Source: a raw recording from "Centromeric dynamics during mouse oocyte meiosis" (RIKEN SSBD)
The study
The project is a set of confocal time-lapses of mouse oocytes in meiosis, on SUMO, the PIAS ligases (SUMO ligases), Sgo2 and PP2A at centromeres, and on centromeric cohesion.

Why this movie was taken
It is one of several recordings of oocytes expressing mEGFP-PIAS1; companion movies show a dominant-negative form (C350S). It was not chosen for what it shows and may be uneventful. Left panel: fluorescence, mEGFP-PIAS1 in green and H2B-mCherry (chromosomes) in magenta, a maximum projection of 10 planes 2.7 µm apart, so depth is lost. Right panel: transmitted light, middle plane only. 0.094 µm per pixel, a field of 30 µm, so only part of the oocyte may be in view. 105 frames about 9.46 min apart, 0 to 983.4 min; the stage at the first frame is not recorded. Whole-field jumps are probably microscope re-centring. Smoothed, gamma 0.8, fixed contrast per channel for this movie alone, so a weak channel can be mostly background; bleaching is uncorrected. Three frames are missing and black.

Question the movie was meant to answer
Where is mEGFP-PIAS1 relative to the chromosomes over the recording, and does its distribution change?

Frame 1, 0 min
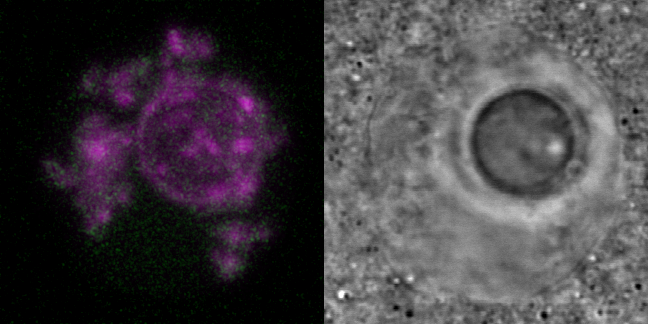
This is a fully grown mouse oocyte held in prophase I, with its germinal vesicle (the large nucleus) still intact. In transmitted light the clear nucleoplasm lies inside granular cytoplasm and contains one big, round, compact nucleolus. Its H2B-mCherry-labelled chromatin is still interphase-like: part wraps the nucleolus as a shell, and the rest hangs in diffuse clumps out in the nucleoplasm, with no separate bivalents. The ring suggests a configuration at or near the surrounded-nucleolus type, which in other work goes with transcriptional silencing and readiness to mature. The brightest spots are probably chromocentres, clustered pericentromeric heterochromatin.

Such oocytes stay arrested while cAMP keeps CDK1 inactive. Once CDK1 activates, the nuclear envelope breaks down, the bivalents condense, a spindle assembles, and separase cuts arm cohesin at anaphase I, while Sgo2-PP2A protects centromeric cohesin for meiosis II. PIAS1 is a SUMO E3 ligase that could modify proteins at chromatin or centromeres, so the recording asks where it sits as this sequence proceeds.

For now mEGFP-PIAS1 is nuclear and concentrated on chromatin. Its signal follows the H2B clumps and perinucleolar shell, is about three or more times weaker in chromatin-poor nucleoplasm, and falls close to zero in the cytoplasm. No distinct centromeric foci stand out, though the projection stacks chromatin from different depths.

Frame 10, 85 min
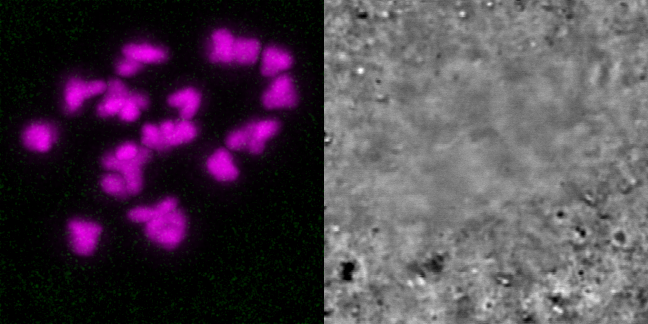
The oocyte has resumed meiosis: its germinal vesicle broke down between 19 and 28 min. At 19 min the nuclear outline was still visible, but the nucleolus was smaller and fading, and chromatin was thickening into strands around it. By 28 min outline and nucleolus were gone and the H2B-labelled chromosomes were compact. This order fits CDK1 activation driving nucleolar disassembly, condensin loading and lamina breakdown.

The chromosomes drew into a tighter cluster by 38 min, then spread from 57 to 85 min into mostly separate, stubby bodies, probably bivalents. They lie in a granule-free zone where microtubules, unlabelled here, are probably assembling and pushing them outward. There is no metaphase plate yet, so this is early prometaphase.

mEGFP-PIAS1 left the chromatin before the envelope had visibly gone. Its nuclear signal held steady from 0 to 9 min, then fell more than tenfold by 19 min, leaving only scattered noise without centromeric foci. The envelope had probably already become leaky, so PIAS1 was released and diluted into the much larger cytoplasm. Bleaching is an unlikely cause, because the preceding interval showed no loss. A small chromosome-bound pool could still escape detection.

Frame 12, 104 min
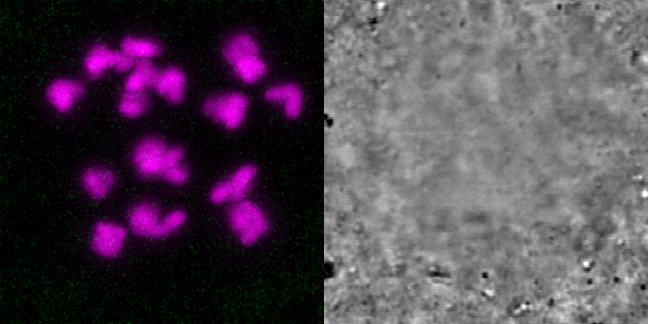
The oocyte is still in early prometaphase, and its bivalents are being rearranged individually rather than drawn onto a plate. Between 85 and 104 min, neighbours separate and regroup: the elongated central group breaks up by 95 min, and by 104 min most chromosomes lie around a largely open interior with one clump still near the middle. In other mouse oocyte work, bivalents at this stage are carried to the surface of a ball of microtubules before a bipolar spindle forms. The granule-free zone surrounding them fits such a ball, but with tubulin unlabelled and depth projected, this is an inference.

Several bivalents now show bent or notched outlines, as expected of homologues held by chiasmata and arm cohesin. Fewer than 20 bodies can be counted, probably because some overlap; no separation of homologues is seen.

mEGFP-PIAS1 remains near noise, with no reproducible enrichment on chromosomes or at centromere-like spots.

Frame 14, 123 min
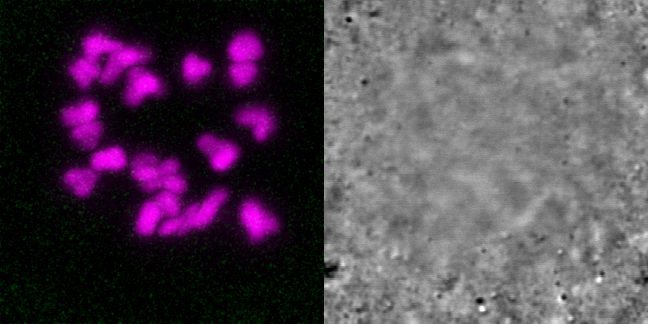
The oocyte is still in prometaphase, and its bivalents are moving further out of the middle into a rough ring. The central clump comes apart: by 113 min a compact bivalent has pulled away from its lobed neighbour, and by 123 min it lies near the edge, having moved about 4 µm in 19 min. The lobed neighbour stays just inside the ring, beside rod-shaped bivalents that have drawn together.

This slow, individual movement fits transport or pushing along unlabelled microtubules. The open centre refines the earlier picture: bivalents spread evenly over a ball would also project onto its middle, so a loose belt seen nearly end-on is more likely. In other mouse oocytes, a "prometaphase belt" around the forming spindle precedes alignment. With depth lost, this remains a guess.

With less overlap, the number of visible bodies approaches 20, consistent with still-joined homologues. mEGFP-PIAS1 shows no enrichment on chromosomes. Its faint diffuse signal has begun to climb across the whole cytoplasm since its low at 38 min, probably because the fusion protein is still being made.

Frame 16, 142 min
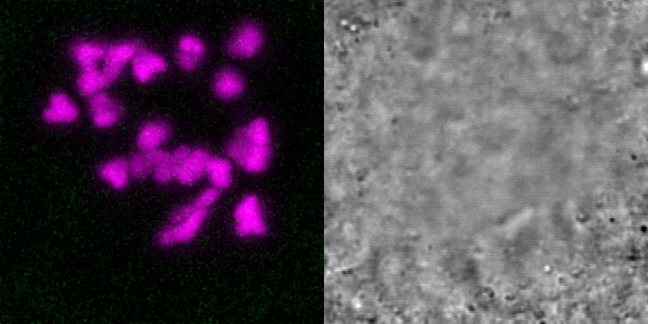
The oocyte remains in prometaphase I, and its bivalents are still reshuffling without forming a plate. Several from the lower half of the ring crowd together at 132 min and by 142 min form an irregular row about 12 µm long, while one bivalent projects just inside it. The upper half stays scattered: two bodies that touched at 123 min are now more than 4 µm apart. They are probably neighbouring bivalents that happened to be in contact. A pair of homologues coming apart cannot be excluded, but nothing like coordinated anaphase is seen.

The ring has lost its regularity, which weakens the reading of a steady belt seen end-on; a tilting, incomplete belt or bivalents shifting over a microtubule ball would fit as well. The row may be transient or partly due to projected depth. One rod-shaped bivalent shows in transmitted light too, so it lies near the middle plane, at the edge of the granule-free zone.

mEGFP-PIAS1 still shows only scattered speckle, with no clear enrichment on chromosomes or at centromere-like spots.

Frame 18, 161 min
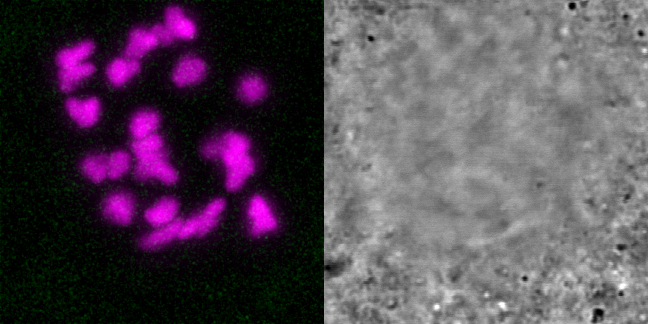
The oocyte is still in prometaphase I, and the row seen at 142 min proved transient: it had broken up by 151 min. Some of its members probably moved outward, leaving a smaller group that by 161 min forms a column about 7 µm long inside the ring. The outer bivalents briefly make a neater ring at 151 min, then scatter again, while the whole set still spans about 20 µm. This reshuffling without compaction suggests that attachments to unlabelled microtubules are short-lived or lateral, with no steady bipolar pulling yet, though depth changes could mimic some regrouping.

Two rod-shaped bivalents at the lower rim lay side by side through 151 min and are nearly end to end by 161 min. They lie along the edge of the granule-free zone, as if sliding along the surface of a microtubule mass, although a change of tilt is possible. No coordinated homologue separation is visible.

mEGFP-PIAS1 shows no chromosomal or centromere-like enrichment, but its diffuse signal keeps rising through the cytoplasm, slightly less in the granule-free zone than outside it. That fits continued synthesis of a mostly soluble protein.

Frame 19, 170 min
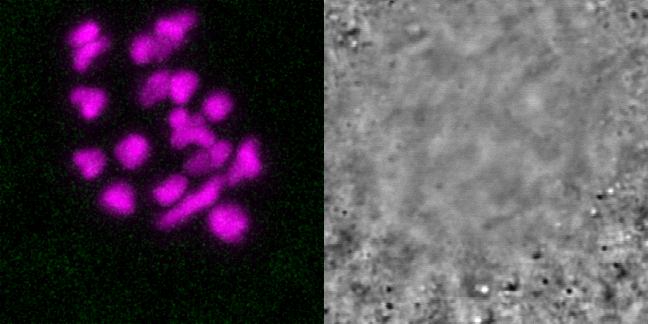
The oocyte is still in prometaphase I. Its bivalents are now closing the open interior, but they are not yet forming a plate. The change is lopsided: bivalents along one flank barely shift, while those on the opposite side seem to come inward, and the set narrows from about 20 to 18 µm. A loose chain now crosses the former gap, and the earlier column is no longer recognisable, though 9.5 min steps make individual identities uncertain. This further weakens the steady-belt reading. It fits bivalents being drawn over or through an unlabelled microtubule mass, or that mass rotating in projection.

The two rim rods now appear as one continuous rod nearly 8 µm long. They may overlap end to end, or one bivalent may be stretched by opposing pulls, but a single frame cannot show bi-orientation. Two touching bodies also move apart, probably neighbours, with no coordinated homologue separation.

mEGFP-PIAS1 still shows no enrichment above noise.

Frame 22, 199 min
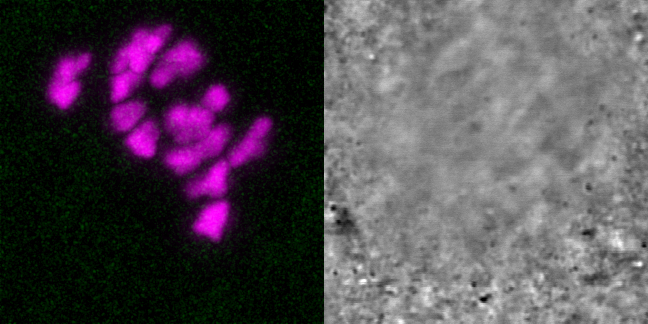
The oocyte appears to be gaining a shared spindle axis, as its bivalents gather into a loose, oblique band. They first leave the open flank for the opposite side. At 189 min they form two groups with two outliers, and by 199 min the gap between the groups has largely filled. Across the band, the set narrows from about 15 to 10 µm between outermost centres, while its length stays near 18 µm.

Many bivalents now lie with their long axes parallel and crossing the band. This fits homologous kinetochores beginning to be pulled toward opposite poles of a forming bipolar spindle, although poles and attachments are unlabelled. It comes about 3 h after germinal vesicle breakdown; in other mouse oocytes a stable bipolar spindle appears at 3.4 ± 1.3 h, after several failed attempts (PMC7253481). The band is too wide and staggered for metaphase, and a pair of touching bodies lags at one end. Early congression is possible, but a single narrow frame does not show that it will hold, and rotation could contribute.

The 8 µm rod did not persist, favouring overlap over sustained stretching. No coordinated homologue separation is visible. mEGFP-PIAS1 continues to rise as a diffuse signal, still without clear enrichment on chromosomes.

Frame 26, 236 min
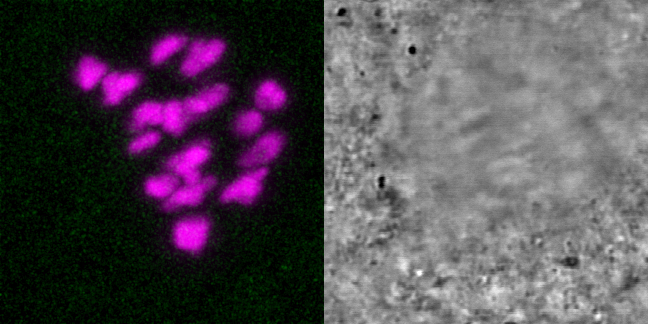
The oocyte has kept a common direction for its bivalents but not gathered them onto a plate: they spread apart along the presumed spindle axis. Between outermost centres, the band widens from about 10 to 14 µm, while its length stays near 18 µm. It begins to loosen at 208 to 217 min, and by 236 min a gap separates four bivalents on one flank from the central group.

Most elongated bivalents still point the same way, which fits a bipolar axis on which attachments remain unstable. In other mouse oocytes, kinetochores repeatedly lose and correct attachments for hours, so bivalents shift along an elongating spindle before aligning. A rotating spindle could also widen the projection: some bodies look rounder, as if partly end-on.

Fewer than 20 bodies are distinguishable, with no coordinated movement to two poles, so this is not anaphase. mEGFP-PIAS1 is now plainly above noise as a diffuse haze through the cytoplasm, but the chromosomes still do not stand out clearly from it.

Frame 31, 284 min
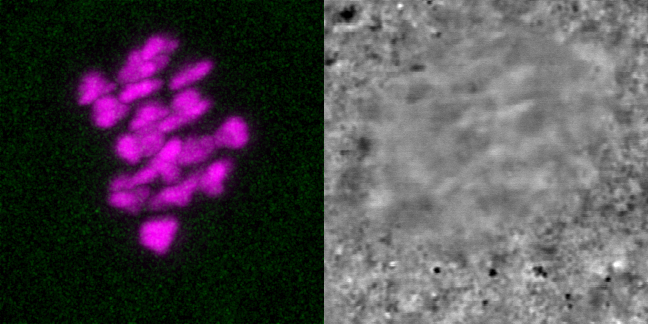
The oocyte is drawing its bivalents together again, now along a clearer common axis, but it has not yet reached metaphase I. The gap on one flank mostly closes between 246 and 255 min as its four bivalents rejoin the central group, so that separation was transient. Two bivalents on the opposite flank lag until about 274 min, then come closer. Between outermost centres, the band narrows from about 14 to 12 µm and shortens from 18 to 15 µm.

More bivalents now look slender, tapered and parallel. This fits a bipolar spindle pulling more homologous kinetochores apart while chiasmata and arm cohesin resist, although microtubules and tension are not shown; transmitted-light streaks in the granule-free zone partly overlie the bivalents, so they are not independent evidence of fibres. The staggered positions suggest that many attachments are still unbalanced, and one compact body remains isolated at the band's end. Tilt could contribute to the narrowing.

Homologues show no coordinated separation. mEGFP-PIAS1 keeps accumulating diffusely, with no clear enrichment on chromosomes or at centromere-like spots.

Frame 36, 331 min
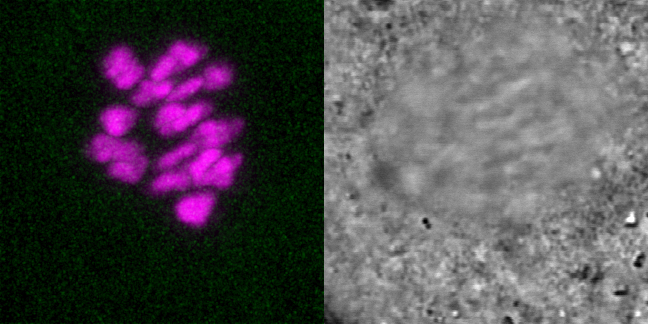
The oocyte is still in prometaphase I: it keeps a common axis for its bivalents, but their gathering across that axis is again not sustained. The set narrows until about 321 min, when most slender bivalents lie parallel. By 331 min, a gap roughly 2 µm wide has opened between the central group and several rounder bodies on one flank. At the band's end, the body that was isolated at 284 min closes on its neighbours, touching them by 321 min and staying close afterwards.

Slender, parallel bivalents fit homologous kinetochores under opposing pull. The rounder flank bodies are probably not stably bi-oriented, or are tilted toward the viewer, so attachment correction or spindle rotation could explain the gap.

No coordinated homologue separation is visible. mEGFP-PIAS1 now shows a weak, even excess over the chromosomes, roughly 1.3 to 1.4 times the surrounding haze, without centromere-like foci. It may be a diffuse chromosome-bound pool becoming detectable as the protein accumulates, although some H2B bleed-through cannot be excluded at this level.

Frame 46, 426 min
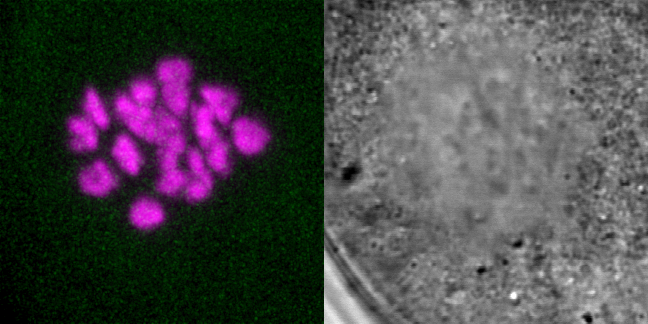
The oocyte remains in prometaphase I: its bivalents keep a shared direction but spread along it, and then that direction turns. From 331 to 397 min the narrow band opens into a rounded array about 15 µm across, and close to 20 bodies can be distinguished by 407 min. Bivalents still joined but not held at one equator fit attachments that remain unstable; a tilting spindle would also widen the projection.

Between 407 and 426 min, the long axes of most slender bivalents swing by nearly 80°. The coordinated change favours rotation of the unlabelled spindle, or of the whole oocyte, over individual reorientation. The array also lies about 3 to 4 µm closer to the visible cell edge than at 331 min, possibly early spindle migration, although a shifted focal plane could contribute.

Homologues do not separate in a coordinated way. mEGFP-PIAS1 is weakly enriched over the bivalents, about 1.4 times the haze around them, still spread along them without sharp foci. The excess has grown while H2B brightness stayed level, so bleed-through alone does not explain it. The haze itself has risen steadily and drops beyond the cell edge, as a protein in the cytoplasm would.

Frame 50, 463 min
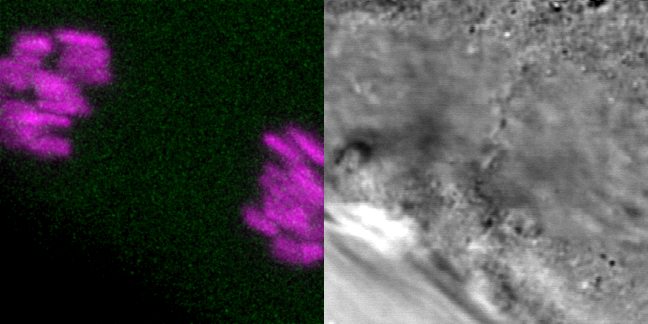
The oocyte has gone through anaphase I. After seven hours of joined bivalents, two chromosome groups now lie about 24 µm apart or more, since the field cuts both. Up to 444 min the bivalents were still joined: they turned onto an oblique axis, became tapered and parallel, and packed into a staggered band across a clear zone lengthening well beyond them, better support for a bipolar spindle than before. No tight metaphase plate was seen, though one could have formed in the unrecorded gap.

Such synchronous separation implies APC/C activation, securin loss and separase cutting arm cohesin. Sgo2-PP2A should spare centromeric cohesin, but sister pairing is not resolvable here. The wide gap suggests spindle elongation as well as poleward movement. A line of granules midway, nearly perpendicular to the axis, may mark the division plane, but a completed furrow is not clear.

mEGFP-PIAS1 is diffusely enriched over the chromosomes, about 1.7 times the surrounding haze at 444 min, and both separated groups carry it at 463 min. No distinct foci or signal between the groups is seen. The association therefore precedes anaphase and survives it. The haze again ends at the cell edge, as expected of cytoplasmic protein.

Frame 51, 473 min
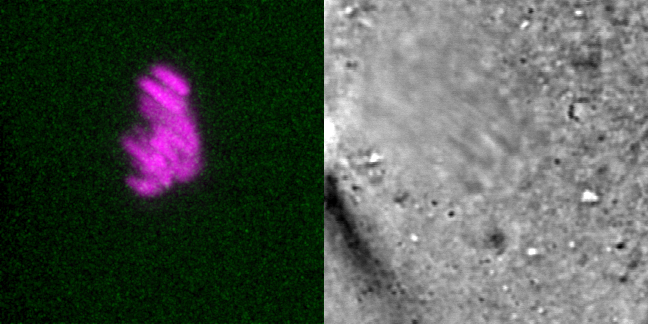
The oocyte appears to be in late anaphase or telophase I, with one set of separated chromosomes packing together. Its shape and slanted rods match the set nearer the granular cytoplasm at 463 min. The apparent loss of the other set is best explained by re-centring, which would carry it out of view, so the final separation cannot be measured.

The chromosomes now overlap in a mass about 12 by 7 µm. Several rods still run parallel, with free ends toward the presumed sister set, as expected if arms trail behind pole-directed kinetochores. They remain condensed: in other mouse oocytes, chromosomes pass to meiosis II without re-forming an interphase nucleus.

A granule-free zone extends toward the missing set, fitting a persistent spindle midzone. The midway granule line is no longer recognisable, weakening it as a marker of the division plane. Granular cytoplasm beyond the mass suggests, without proving, that this set stays in the oocyte.

mEGFP-PIAS1 is clearly enriched over this mass, nearly twice the cytoplasmic level, as an even coat without foci. Packing of chromosomes into a smaller area raises the projected signal, so this step need not mean new recruitment.

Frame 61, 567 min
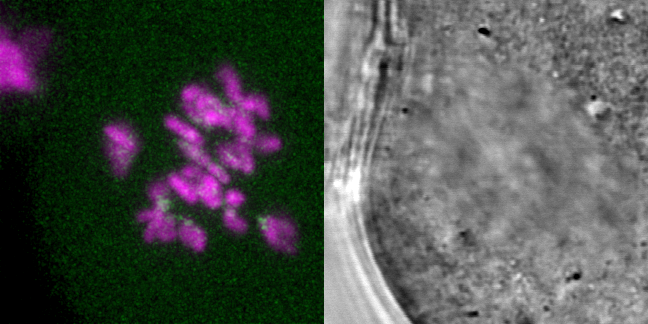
The oocyte has passed directly into meiosis II, and mEGFP-PIAS1 changes on its chromosomes from an even coat to bright patches. After anaphase, the retained set curls into a compact C-shaped mass by 501 min, loosens from 520 min, and spreads over about 18 µm by 548 min without an interphase nucleus being seen. The spread bodies are probably dyads, sister chromatids held by centromeric cohesin. Another H2B-labelled mass lies beyond the oocyte's edge at 567 min, probably in the first polar body, supporting the earlier guess that the followed set stayed behind.

From 482 to about 511 min an H2B-free mEGFP-PIAS1 body also lies just outside the oocyte's edge, about 16 µm from the chromosomes on the side they face. It is nearly three times brighter than cytoplasm at 501 min. It is probably the midbody left by the spindle midzone between oocyte and polar body, although the field cuts it.

The even signal strengthens to 511 min. Patches appear at 520 min, are strongest at 530 to 539 min, then weaken; by 567 min they remain on many dyads but are bright on only a few outer ones. Several sit midway along elongated or bent dyads, where telocentric mouse sisters should join. This suggests pericentromeric recruitment, perhaps through SUMO substrates or altered phosphorylation as the cell leaves meiosis I, but no centromere marker confirms it. H2B-bright chromosomes without patches argue against bleed-through, and bleaching cannot explain the gain.

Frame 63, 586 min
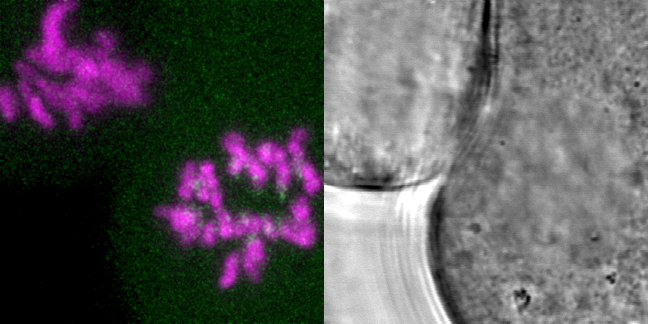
The oocyte is gathering its probable dyads into a prometaphase II ring. The isolated body on the polar-body side can no longer be picked out as an outlier by 577 min, and the body at the opposite flank moves closer. By 586 min most chromosomes surround an open interior, in an array about 15 µm across. This fits chromosomes arranged around an unlabelled meiosis II spindle seen nearly end-on, although projection could mimic the hole.

mEGFP-PIAS1 persists as weak patches on many dyads, no brighter than at 567 min and well below the earlier peak. Some patches now face the ring's interior, with chromosome arms pointing outward. That supports a pericentromeric position, because centromeres would sit nearest the spindle, but it still needs a marker.

The first polar body is now clearer: a membrane boundary separates it from the oocyte. Its chromosomes remain condensed as overlapping rods with only a faint, even PIAS1 excess over the polar-body cytoplasm and no distinct patches. Patch formation may therefore need something the oocyte retains, unless focus, depth or the polar body's smaller amount of PIAS1 hides it.

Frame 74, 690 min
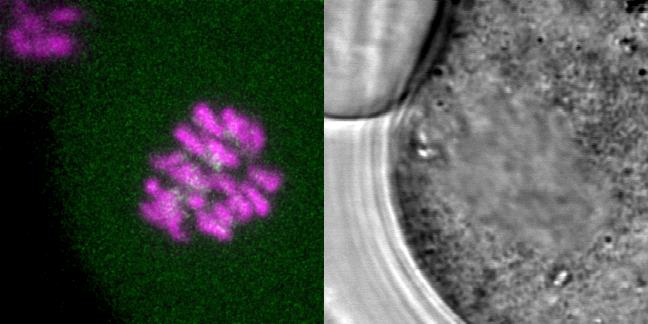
The oocyte is in prometaphase II and is probably organising its dyads on a bipolar meiosis II spindle, but has not settled them into a metaphase plate. The ring opens by 605 min and many dyads lie parallel by 624 min. They then alternate between a rounded, scattered array (643 and 671 min) and a narrower band (652 min), ending at 690 min as a staggered array, roughly 14 by 11 µm. The granule-free zone tends to look elongated along the rods when they are parallel, and rounder when they form a rosette. This favours a tilting spindle, seen alternately from the side and nearer end-on, over repeated loss of alignment, although unstable attachments could contribute.

mEGFP-PIAS1 remains as weak patches, harder to pick out at 624 to 652 min and clearer on several inner dyads at 671 and 690 min. Their inward position still suggests pericentromeric chromatin, without proof. The polar body's visible chromosomes stay condensed without distinct patches. No coordinated sister separation is seen.

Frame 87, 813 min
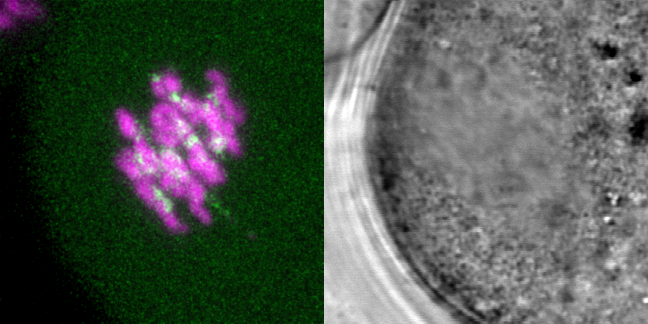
The oocyte remains in prometaphase II, with more mEGFP-PIAS1 collecting at restricted sites on its dyads. Through 728 min the signal is mostly weak patches; from about 738 to 747 min brighter, compact foci appear, varying between frames but persisting to 813 min. Bleaching cannot explain the gain. Several foci now lie where two nearly collinear arms meet, strengthening the pericentromeric reading for telocentric sisters, still without a marker.

A thin PIAS1-positive strand, 2-4 µm long, also projects beyond one side of the set from 747 to 813 min, roughly along the rods. Its persistence argues against noise. It could be PIAS1 on stretched chromatin too thin for H2B to show, as a faint H2B speck sometimes lies near its tip, or on a microtubule bundle.

The dyads alternate between parallel and rounder arrangements and end parallel, but still span about 15 by 12 µm, so no tight metaphase plate has formed. No coordinated sister separation is visible.

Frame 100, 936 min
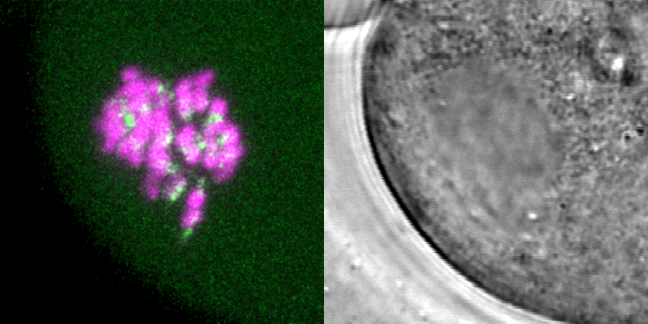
The oocyte is still in prometaphase II and has not held its dyads at a stable plate. Their long axes turn together by about 60° from 813 to 870 min. They are less ordered at 889 to 908 min and lie on yet other axes, nearly perpendicular to the 870 min direction by 927 min. The simplest reading is one continuing rotation of an unlabelled spindle, although a frame is missing in between. By 936 min the dyads form two clumps with a narrow, irregular cleft. Tilting could produce this; without clear movement to opposite poles, it is not evidence for anaphase II.

One chromosome body detaches from the set at 842 min, when it lies about 9 µm from the set's centre on the polar-body side, roughly along the rods. It reaches about 14 µm at 851 min, returns to about 10 µm by 870 min and is no longer distinct by 889 min, so it probably rejoined. An excursion of this kind fits a dyad drawn toward one pole before its sister kinetochores are balanced. At 936 min another body projects outward.

mEGFP-PIAS1 persists as compact foci, several inside a chromosome rosette. However, the projecting body carries signal at both ends, so pericentromeric binding may not explain every site. The outer strand stays on its flank until 870 min. The short strand at 898 min and the projecting body's end focus lie on a different side of the set, so they need not be the same structure.

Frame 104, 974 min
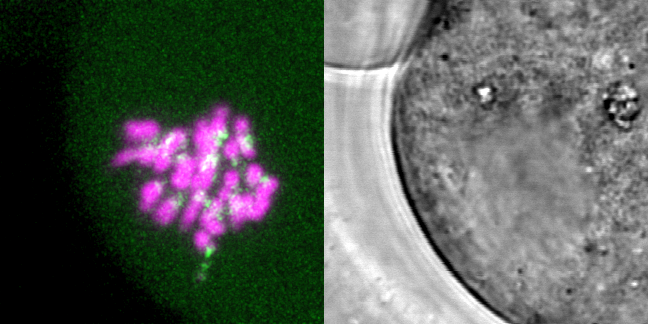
The oocyte remains in prometaphase II, and its two clumps merge again rather than moving to opposite poles. The cleft fills from 946 min and is largely gone by 955 min, so it was a transient rearrangement, possibly exaggerated by tilt, and not anaphase II. Many dyads then lie roughly parallel, as expected on an unlabelled bipolar spindle, but some on one flank stay oblique. At 974 min the set still spans about 15 by 14 µm, without a tight plate.

The projecting chromosome is drawn back against its neighbours by 955 min, while the mEGFP-PIAS1 focus at its outer end lengthens into a strand about 3 µm long. It lies where the turning rods would not have carried the earlier strand, so it is probably a second example rather than the first one reappearing. Staying with this chromosome's end, with faint H2B near its tip, favours stretched chromatin, perhaps pericentromeric and under spindle pull, although a PIAS1-coated microtubule bundle remains possible. Elsewhere PIAS1 persists as restricted foci, several between closely apposed arms.

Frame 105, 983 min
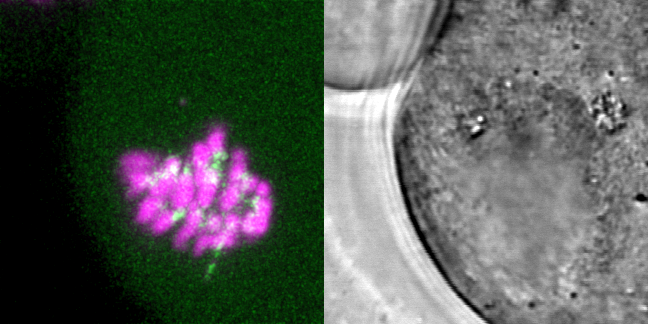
The oocyte ends the recording in meiosis II, still in prometaphase or nearing an unsettled metaphase, with its dyads packed more closely but no tight plate. Gaps between many rods narrow and most lie parallel, while the set shrinks slightly to about 14.5 by 12.5 µm. That is within earlier fluctuations, so it does not establish lasting congression. Sisters do not separate toward opposite poles.

mEGFP-PIAS1 stays in restricted foci, including a bright one between two nearly collinear arms, as expected at a telocentric sister junction. The outer strand persists, about 3 µm long and broken into spots. The chromosome it extended from now seems to lie sideways, with the strand's base near its middle, which would fit pericentromeric chromatin stretched poleward. However, H2B is no longer clear at the tip, so a microtubule bundle remains possible.

Over the recording, PIAS1 moved from chromatin in the germinal vesicle, through loss at breakdown and a slowly building, even association with the meiosis I chromosomes, to dyad-associated patches and foci in meiosis II.

